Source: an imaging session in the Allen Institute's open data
# Somatostatin cells that follow the eye and wait for a repeat

Somatostatin (Sst) interneurons are often pictured as a blanket of inhibition. They pool the output of many nearby excitatory neurons and return a smooth signal that says how much is going on. The 15 Sst cells recorded here, in one mouse's primary visual cortex, were far more particular than that.

They preferred different pictures, and their preferences depended on where the eye was pointing. A gaze shift of roughly nine degrees typically changed a cell's response to its best picture twofold, and in one striking case raised a response twelvefold. Most of them also held back when the picture changed, giving about half their response on its first flash and reaching full strength on the second or third. Their activity therefore depends on where a picture falls on the retina, on whether it has just been seen, and on whether the animal is running.

## The circuit and the experiment

Other work has established the wiring. Sst cells in the upper cortical layers inhibit the dendrites of excitatory pyramidal neurons. The synapses that excite them strengthen during repeated firing, so they are recruited late (J Neurosci 2023, PMC10601374). They are in turn inhibited by a second class of interneuron, the VIP cells, which carry signals about arousal and movement.

This session comes from the Allen Institute's Visual Behavior project. The mouse, a 194-day-old male, carried the calcium indicator GCaMP6f in its Sst cells. One plane, 275 micrometres deep and so probably in lower layer 2/3, was imaged 31 times a second. The head was fixed and the mouse was free to run on a disc.

For an hour, one of eight natural pictures flashed for 250 ms every 750 ms. After typically 13 flashes the picture changed, and a prompt lick earned water. There were 284 changes, and 179 flashes were omitted without warning. Five minutes of grey screen followed, then ten showings of a 30-second film. The mouse had been trained on other pictures, and this was its fourth session with these.

It ran for 79% of the hour but worked for only part of it. In the first 20 minutes it caught 30 of 65 changes, while also licking at 18% of comparable unchanged flashes. In the last 20 minutes it caught 1 of 113. The session thus slides from a loosely performed task into what is nearly passive viewing.

A response below means the brightening of a cell body caused by a flash, with the surrounding glow removed. It is a percentage of a resting level that includes much background light, so it understates the change in dim cells. The glow included a little light from the screen itself, which confirmed the stimulus timing to within one imaging frame.

## Neighbouring cells prefer different pictures

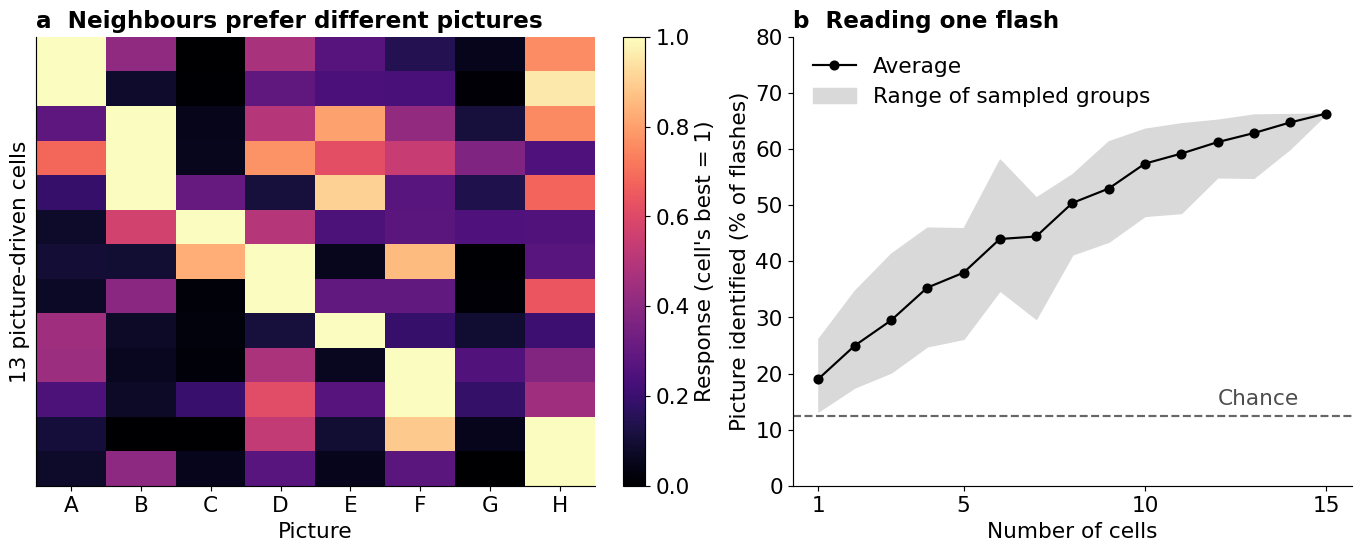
Thirteen of the 15 cells responded reliably to the flashes. They began to brighten about 90 ms after a picture appeared and peaked at about 260 ms. A cell's best picture brightened it by 3 to 21%. The typical cell responded detectably to six of the eight pictures, but only two drove it to more than half its maximum. Seven different pictures were the favourite of at least one cell (panel a). The preferences of two cells were barely related, with a median correlation of 0.16, and close pairs were no more alike than distant ones.

This variety makes a few inhibitory cells informative. On flashes held out for testing, one cell identified the picture 19% of the time, against 12.5% by chance. Five cells reached 38%, ten reached 57% and all 15 reached 66%, with no plateau yet (panel b).

The cells said much less about the task. On a scale where 0.5 is chance and 1 is perfect, they separated changes from repeats at 0.63. They separated the few caught changes from missed ones at 0.57, which was within the range of shuffled data.

If every Sst cell averaged the same pool of pyramidal neurons, all would rank the pictures alike. These cells probably draw on different pools, or weight a few of their inputs heavily.

## A small eye movement rewrites the preferences

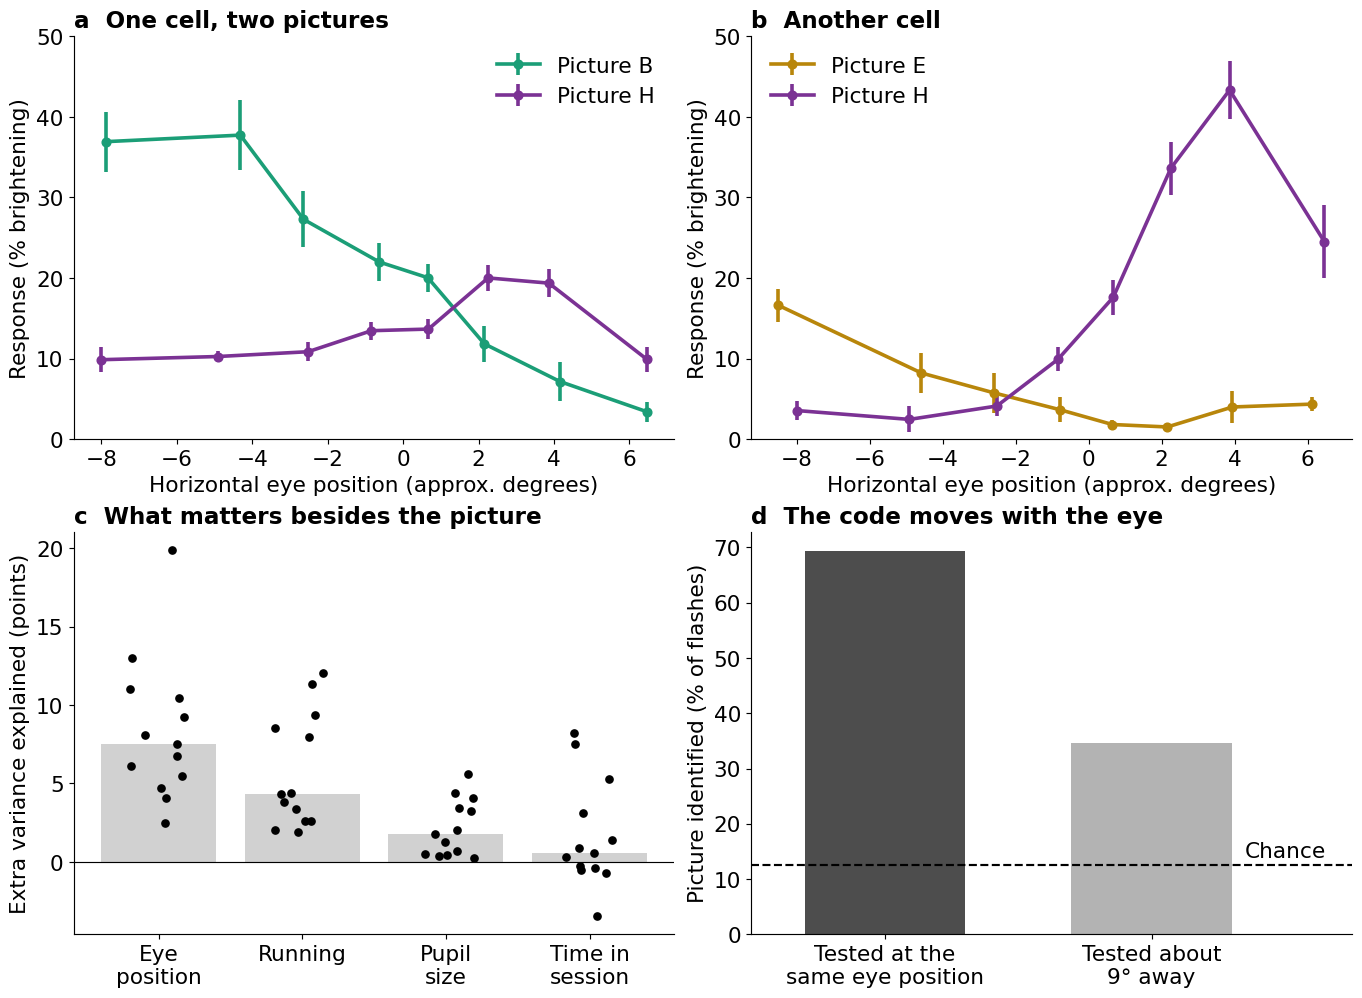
The eye of a head-fixed mouse is not still. This one jumped sideways by about three degrees or more between 13% of successive flashes, and spent most of the hour within a range of about 12 degrees. The angles are approximate, because they assume an eye of standard size.

The cells were very sensitive to these shifts. Compare the quarter of flashes with the eye furthest to one side and the quarter with it furthest to the other, about nine degrees apart. One cell's response to picture B fell from 33% to 6%, while its response to picture H rose from 10% to 17% (panel a). Another cell's response to H rose from 3% to 35% (panel b). Across the 13 cells, the ranking of pictures agreed closely between separate sets of flashes at the same eye position (correlation 0.94) and poorly between the two positions (0.38).

Picture identity explained 19% of the flash-to-flash variance in the typical cell. Eye position added 7.5 percentage points on held-out flashes, compared with 4.3 for running, 1.8 for pupil size and 0.5 for time in the session (panel c). The effect exceeded every one of 100 time-shifted controls in all 13 cells. A readout of the population learned at one eye position named the picture 69% of the time there, and 35% of the time at the other position (panel d).

Eye movements tend to accompany arousal and body movement, but those do not account for the effect. Eye position still added 9 points once running, pupil size, brain motion and time were allowed for. In 9 of the 13 cells, the same shift strengthened the response to one picture and weakened it to another, which a general change of gain or focus could not do. The effect was also immediate. Across 352 eye jumps made while the picture stayed the same, responses changed on the next flash by about the amount that the new position predicted (median correlation 0.54).

The likely mechanism is simple: the eye slides a different part of the picture onto the region of retina that feeds the cell. The surprise is how short a slide is enough. Sst cells are known for responding well to large stimuli, yet these cells register a shift of a few degrees. They may pool widely but unevenly. Receptive fields were not mapped, so their size and the features responsible are unknown.

## Nine cells hold back on the first flash

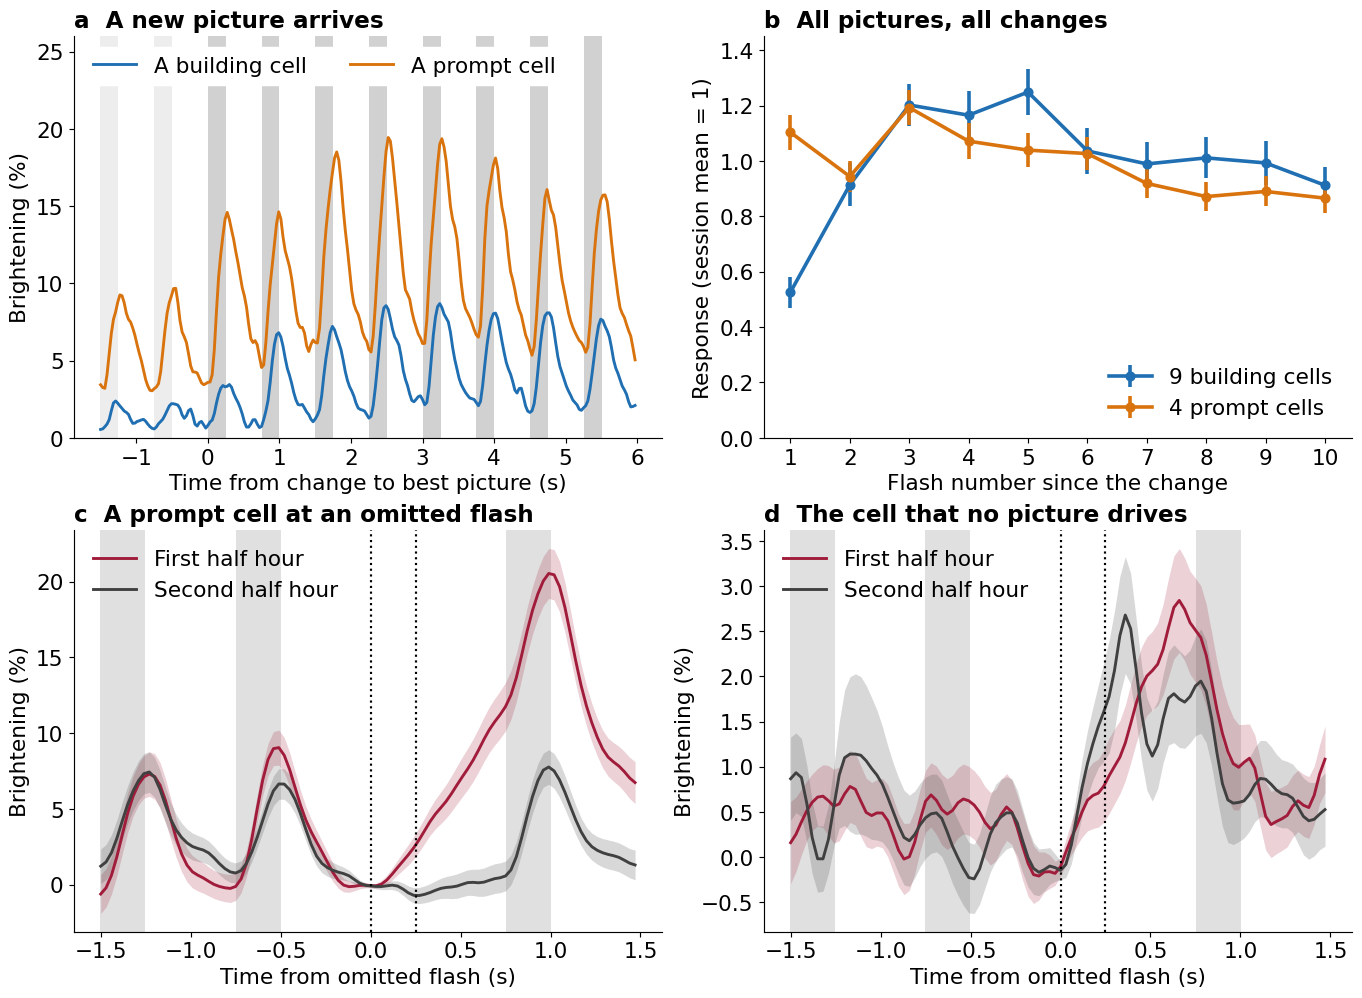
Most visual neurons respond best to a new stimulus and then adapt. Taken together, these 13 cells did the reverse. Their response to the first flash after a change was 60% of their response to the third to fifth flashes (95% interval 52 to 67%).

That average hides two behaviours (panels a and b; grey bands mark flashes). Nine cells, which I will call building cells, gave 45% of their later response on the first flash, with individual values from 24 to 65%. The shortfall was individually significant in seven. On average they reached full strength on the third flash, 1.5 seconds after the change, but when the mouse kept running they got there on the second. Four prompt cells responded fully at once, at 91 to 110%. The grouping was drawn after seeing the data and may divide a continuum, but the differences between cells were consistent between the two half hours (correlation 0.81). Both groups then adapted mildly, and by the ninth flash the population had lost about 17% from its peak.

Early in the session the mouse braked and licked at changes, which could by itself weaken responses. It explains only part of the first-flash shortfall. On 51 changes with no licking, continuous running and a steady eye, building cells still gave only 61%. In the last quarter hour, when the mouse ignored the changes, they gave 31%, and even prompt cells dipped to about 80%. The build-up needs neither a reward nor a lick.

Two observations limit the claim. Calcium left over from the previous picture affects the estimate: judged by brightness reached rather than by the rise, the population's first response was 80% instead of 60%. And the diffuse glow around the cells, which includes Sst axons and dendrites, showed no first-flash dip. Total Sst output may therefore dip less than these cell bodies do.

Strengthening excitatory synapses are one candidate mechanism. An omitted flash lengthens the pause to 1.25 seconds, which should let them relax. Once leftover calcium was allowed for, it cut the building cells' next response to about 80% and did not weaken the prompt cells. Another candidate is inhibition from VIP cells, which in this task are driven by pictures the mouse was not trained on (Garrett and colleagues, eLife 2020). One result sits awkwardly with a purely local synaptic account. An eye jump also gives a cell new input, yet it did not restart the build-up. Responses just after a jump were, if anything, larger than expected.

Sst cells in layer 4 respond more to familiar than to novel gratings (J Neurosci 2021, PMC8287992), but that familiarity is learned over days, whereas this build-up restarts at each change. My guess is that the building cells leave pyramidal dendrites less inhibited for about a second whenever the scene is replaced.

## Two cells respond when a flash is missing

When a flash was omitted, 13 cells stayed flat or continued to fade. Two brightened during the gap (panels c and d above; dotted lines mark the missing flash).

One was a prompt cell with strong picture responses. In the first half hour it climbed steadily through the gap, by 9.4%, which is more than its average response to a real flash. In the second half hour the climb was gone, at 0.3%, although its picture responses had barely changed (6.8% and then 5.9%). The contrast held when the mouse was running and not licking, and when its speed was steady. The ramp faded over the same period as the mouse's interest in the task. One session cannot separate lost engagement from the passage of time.

The other was the only cell that nothing on the screen drove convincingly, neither the pictures nor the film. It brightened by about 2% during omissions in both halves of the session, while the surrounding glow stayed flat.

Ramping through an omission is a known signature of VIP cells (Garrett and colleagues, 2020), and VIP activity should push Sst cells down. These two cells may belong to a subtype that shares the input to VIP cells, or the genetic label may have caught cells of another kind. The ramp need not be a prediction. Release from a suppression that each flash normally renews would look much the same.

The remaining cell of the 15 only seemed unresponsive to pictures. It answered a single picture, and only with the eye turned to one side: 4.3% there and nothing on the other side. It also followed the film reliably.

## Running nearly quadruples the response

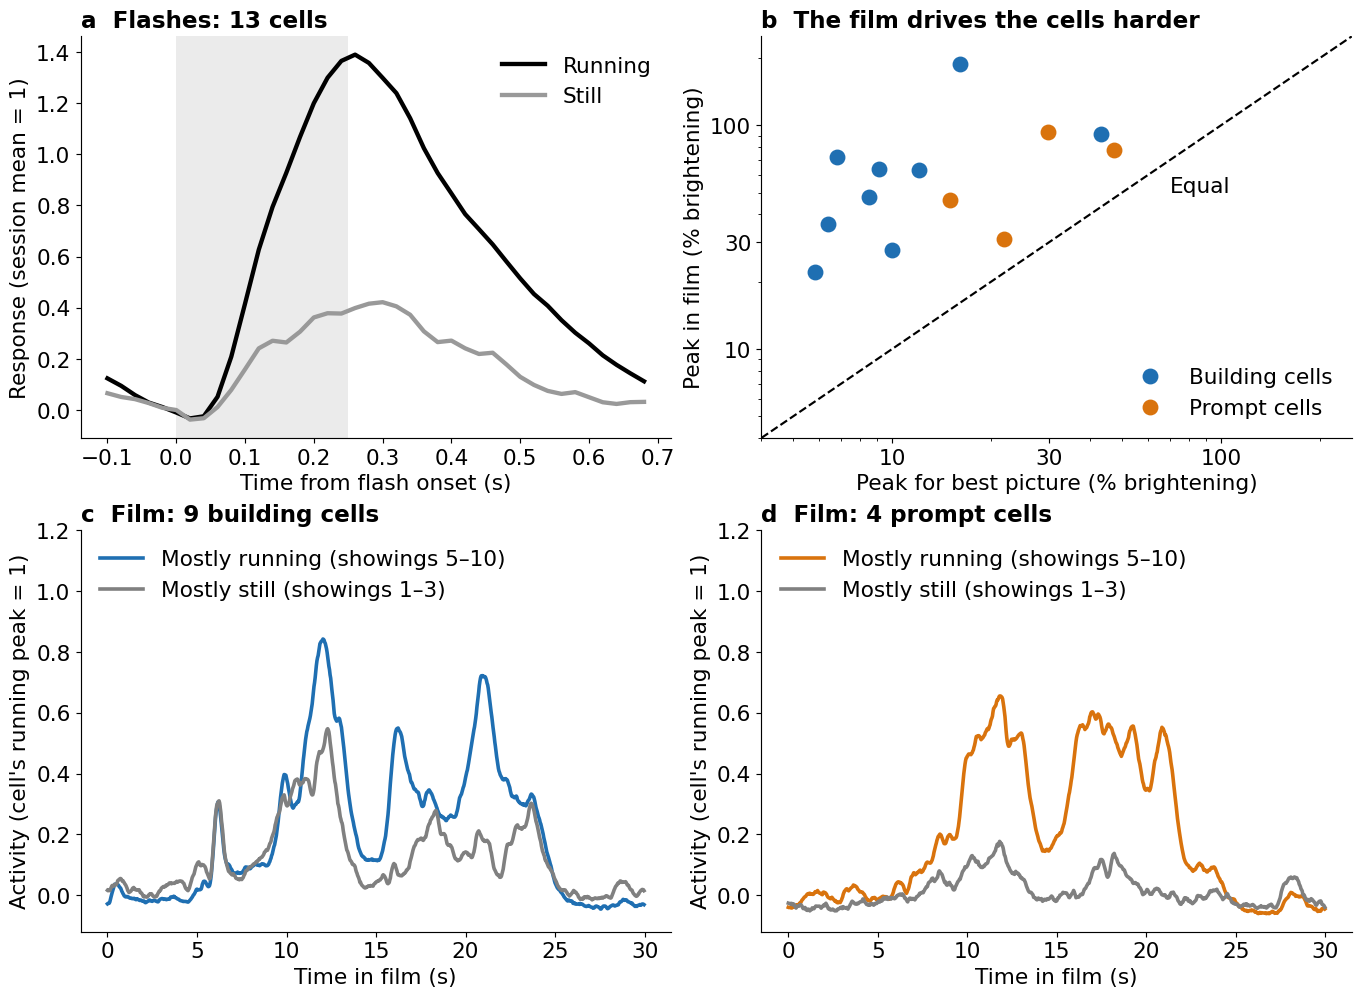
When the mouse stood still, the typical cell's flash response was 27% of its size during running, for the same pictures in the same part of the session (panel a). All 13 cells showed this, with values from 15 to 36%. The picture could be identified on 75% of running flashes and only 36% of stationary ones. Running could itself be read from the cells, at 0.70 from three cells and 0.82 from all 15 on the scale used above.

The effect survived the removal of licking periods and the matching of eye position. Pupil-linked arousal did not account for it either. With pupil size matched, stationary responses were 23% of running ones, and during fast running a larger pupil added only about 7%. On the grey screen, running brightened the typical cell by just 0.5%, against 2.3% during the preceding flashes. Running mainly multiplies visual drive in these cells.

A simple model holds that running excites VIP cells, which silence Sst cells. These results go against it and agree with reports that running enhances Sst responses when there is something large to see (eLife 2016, PMC5030095; Neuron 2018, PMC5946730). Extra excitation from pyramidal neurons probably outweighs the extra VIP inhibition. The indicator exaggerates differences between weak and strong firing, so the change in spike rate may be smaller than fourfold.

## The film drives the cells harder, in shared stretches

All 13 cells reached higher peaks in the film than for their best picture late in the task, by a median factor of 3.8 (panel b above; peaks include leftover calcium). Much of that probably reflects calcium accumulating under continuous stimulation. With the mouse running, the steepest quarter-second rise in the film was only about 1.4 times that for the best picture at the best eye position. The pattern was highly repeatable, with correlations of at least 0.92 between the averages of odd and even showings in 14 of the 15 cells.

The cells largely agreed about which parts of the film to answer. Their time courses had a median correlation of 0.64, and every pair was positively correlated. The mouse's running also followed the film, but the correlation was still 0.48 in showings when it barely moved. Most activity fell in two stretches, about 10 to 13 and 16 to 24 seconds in. Sustained motion across the scene may recruit all their input pools at once, though the film's content was not available to check this. Within those stretches the cells peaked at different moments and correlated at only 0.26, so even here the blanket was patchy.

The two groups defined by the flashes parted again here. The mouse was mostly still for the first three showings and mostly ran during the last six. In the early showings, building cells gave a median 61% of their later film response and prompt cells only 24% (panels c and d). Across cells, the weaker the first-flash response, the stronger this early film response (rank correlation −0.82).

This hints at two kinds of Sst cell. Other work with sustained gratings finds both depressing and sensitizing Sst cells, although there the sensitizing ones were a 32% minority (Nat Commun 2022, PMC8873261). The evidence here is thin, and stillness may not be the cause. In those early showings the mouse was licking and its eye was often hidden, probably by grooming. During pauses in the later showings the gap was much narrower, about 65% against 50%, and running affected the two groups about equally during the task. The prompt cells were also among the brightest, so indicator level or resting firing rate could contribute.

## Preferences outlast the mouse's interest

Over the hour the mouse stopped working and its pupil widened by 16%, yet the picture code changed little. Each cell's preferences in the first and last quarter hours had a median correlation of 0.90. A readout learned in the first quarter hour was 55% correct in the last, close to the 60% of one learned there. This suggests that the preferences do not depend on the mouse working at the task.

The typical response ended at 87% of its starting size because the mouse ran less; on running flashes alone it ended at 112%. Individual cells ranged from 57% to more than threefold. Those differences followed each cell's resting brightness (rank correlation 0.74), as expected if the focal plane drifted slowly. They should not be read as learning or habituation.

In this one mouse, then, an hour and a loss of motivation altered the cells' picture preferences less than a single glance did. Whether the pyramidal dendrites they contact receive equally specific inhibition, or an average over many Sst cells that blurs it again, is something this recording cannot show.

